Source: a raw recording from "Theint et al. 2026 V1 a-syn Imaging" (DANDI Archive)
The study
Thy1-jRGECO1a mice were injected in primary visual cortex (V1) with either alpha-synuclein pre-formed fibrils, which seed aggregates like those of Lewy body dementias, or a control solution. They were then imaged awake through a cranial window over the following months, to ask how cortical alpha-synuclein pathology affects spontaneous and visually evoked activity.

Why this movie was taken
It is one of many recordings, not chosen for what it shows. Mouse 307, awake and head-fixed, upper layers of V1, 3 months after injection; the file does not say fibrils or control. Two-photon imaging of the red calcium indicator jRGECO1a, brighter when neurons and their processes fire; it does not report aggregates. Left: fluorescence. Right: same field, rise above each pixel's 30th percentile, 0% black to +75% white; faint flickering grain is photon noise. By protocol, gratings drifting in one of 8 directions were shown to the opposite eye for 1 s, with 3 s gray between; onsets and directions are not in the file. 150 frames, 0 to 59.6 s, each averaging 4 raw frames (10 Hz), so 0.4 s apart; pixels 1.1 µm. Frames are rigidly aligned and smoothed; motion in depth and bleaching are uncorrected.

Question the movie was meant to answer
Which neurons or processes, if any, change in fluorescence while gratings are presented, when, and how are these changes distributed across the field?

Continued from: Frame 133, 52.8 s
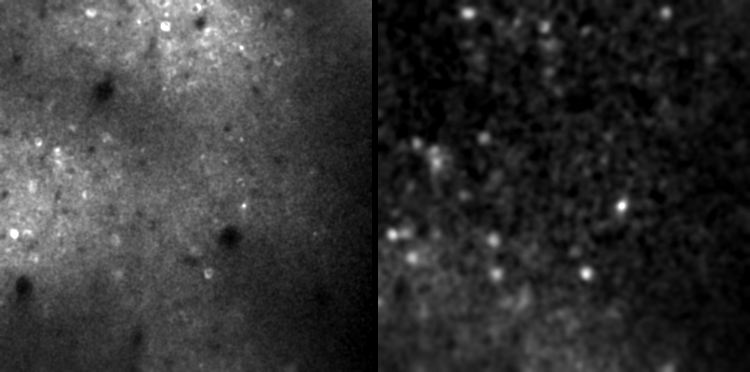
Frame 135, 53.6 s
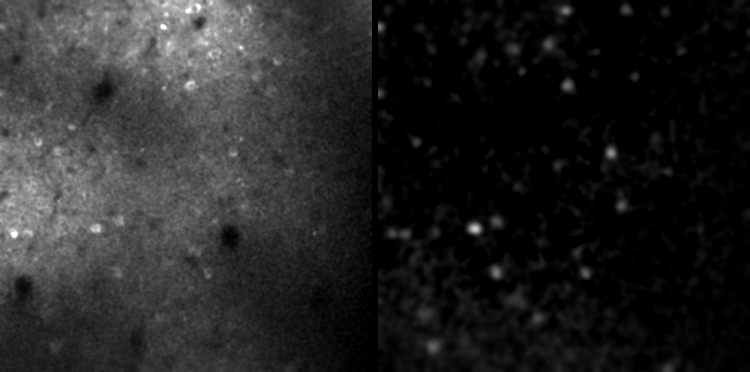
The shared event winds down over 0.8 s, and a few previously quiet neurons fire as it ends. Members fall silent at different rates: one central soma has vanished by 53.2 s, and the touching pair at the field edge dims. The two somata flanking the probable vessel stay bright at 53.2 s and are weak by 53.6 s, so they probably kept spiking for about 0.4 s and then stopped. Another soma dims, then holds through 53.6 s as the background falls, which suggests further spikes.

At 53.6 s one soma jumps from near rest to the strongest in the field, beside a weaker neighbour, while two others rise farther off. They also brighten in the fluorescence itself, favouring short bursts. Most neuropil drops to or below baseline in that same 0.4 s and survives mainly in the dim zone, so tilt may contribute to the background change. A brief shared rise followed by scattered onsets fits a grating response, but also arousal-related or spontaneous firing.

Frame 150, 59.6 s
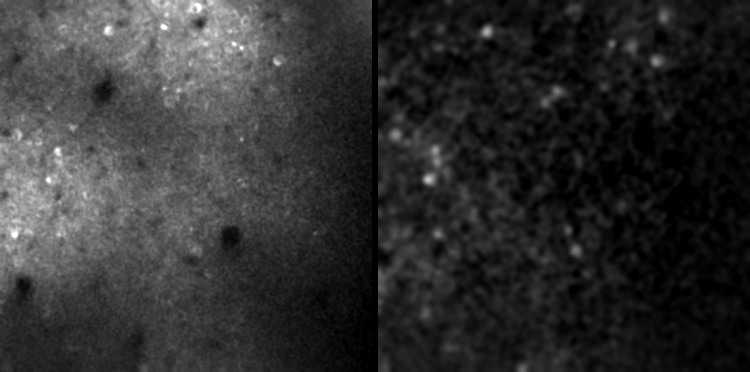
The circuit fires in sparse relays around one deep lull and ends with a broad neuropil rise carrying few strong somata. The soma that jumped at 53.6 s stays strong at 54.4 s as more than a dozen others rise, and two more are intense at 54.8 s, so recruitment had not ended. By 55.6 s nearly all are quiet, and one of the opening neurons flares. It stays strong at 56.0 s, then the whole field dims by about 12% at 56.4 s.

At 57.6 s two neighbouring somata stand out against a dark background; by 58.4 s one is the strongest in the field while the other has dimmed, so each probably has its own spike timing. A steadily bright edge soma also climbs from 56.8 to 58.4 s, suggesting repeated spiking.

At 59.6 s the flared neuron is quiet, but the 55.6 s soma returns 4 s later, another opening neuron is raised with it, and so is one active at 54.4 s. The 56.4 s lull lies 12 s after that at 44.4 s. These returns at multiples of 4 s support pacing by the grating cycle, but without stimulus times no response can be assigned to a particular direction or to grating onset.

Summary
Neurons, mainly pyramidal, in this awake V1 fire in brief bursts within small, changing groups. Spiking admits calcium and brightens jRGECO1a; clearance and unbinding dim it fast, halving in about 0.11–0.18 s in anaesthetised Thy1 mice (PMC6181368), so most abrupt fades need no focal shift and signals lasting a second imply continued spiking. Neuropil pools many axons and dendrites, so its rises may report shared input.

At 0.0 s three somata stand out. Larger groups include 1.2–2.0, 4.8–5.2, 6.4–7.2, 10.8, 17.2–18.4, 20.8, 26.0–26.8, 30.8, 34.8, 37.2–38.8, 41.2, 45.2–46.4 and 52.4–54.8 s. Members start and fade at different moments.

Field-wide dips of roughly 6–13% recur near 0.4, 8.4, 16.4, 24.0, 28.4, 32.4, 36.4, 40.4, 44.4 and 56.4 s, at multiples of about 4 s. Activity is therefore intermittent, partly shared and paced by a 4 s cycle, without one fixed ensemble.

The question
Largely yes. Of 114 neurons with clear local rises, about half vary with a 4.0 s period, the protocol's grating interval, against about 9% at other periods. In two blank-screen recordings of this mouse only 8% and 4% do. In grating recordings from other mice, two show 44% and 48%, but a third shows little. Locking survives when dip frames are left out (39%).

Most locked cells build up after the dip and peak about 2 s later; a smaller group fires in the second before the next dip. They are scattered, with more active cells in one half; the dim zone contributes less, perhaps through poor signal. Single neurons often skip cycles, as direction tuning would predict. Neuropil also varies at 4 s. Isolated processes are not resolved convincingly.

Because onsets and directions are missing, responses to grating onset, grating end, or movement and arousal linked to the stimulus cannot be separated. Direction tuning and any effect of alpha-synuclein cannot be judged.

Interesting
1. Neurons take different phases of the cycle. Two opening cells recur together, at 0.0, 4.0, 7.6, 19.6, 28.0, 39.6, 52.0 and 59.6 s, just before the dips would fall, while most cells fire after them. They could mark grating onset and offset, or suppression by one and release by the other. The phases are fairly certain; their cause, and that of the dips, is not. Fine structure stays matched during dips, so no change of plane is evident, but a small one is not excluded. Test with stimulus logs, pupil and movement tracking and a calcium-independent marker.

2. Close neighbours fire at different times, as in the central pair at 45.6–46.0 s and the edge pair at 49.2–52.0 s. They could differ in tuning or local inhibition. I am moderately sure. Test with fast volumetric imaging and tuning measurements.

3. Some small puncta and one edge soma stay bright even in quiet periods (13.6, 42.0 s). In other work jRGECO1a accumulates in lysosomes, including in Thy1 mice (PMC4846379, PMC6181368), which may explain the puncta; the soma could have high resting calcium or heavy expression. Persistence is clear, identity is a guess. Test with lysosomal and alpha-synuclein staining, lifetime calcium imaging and control mice.

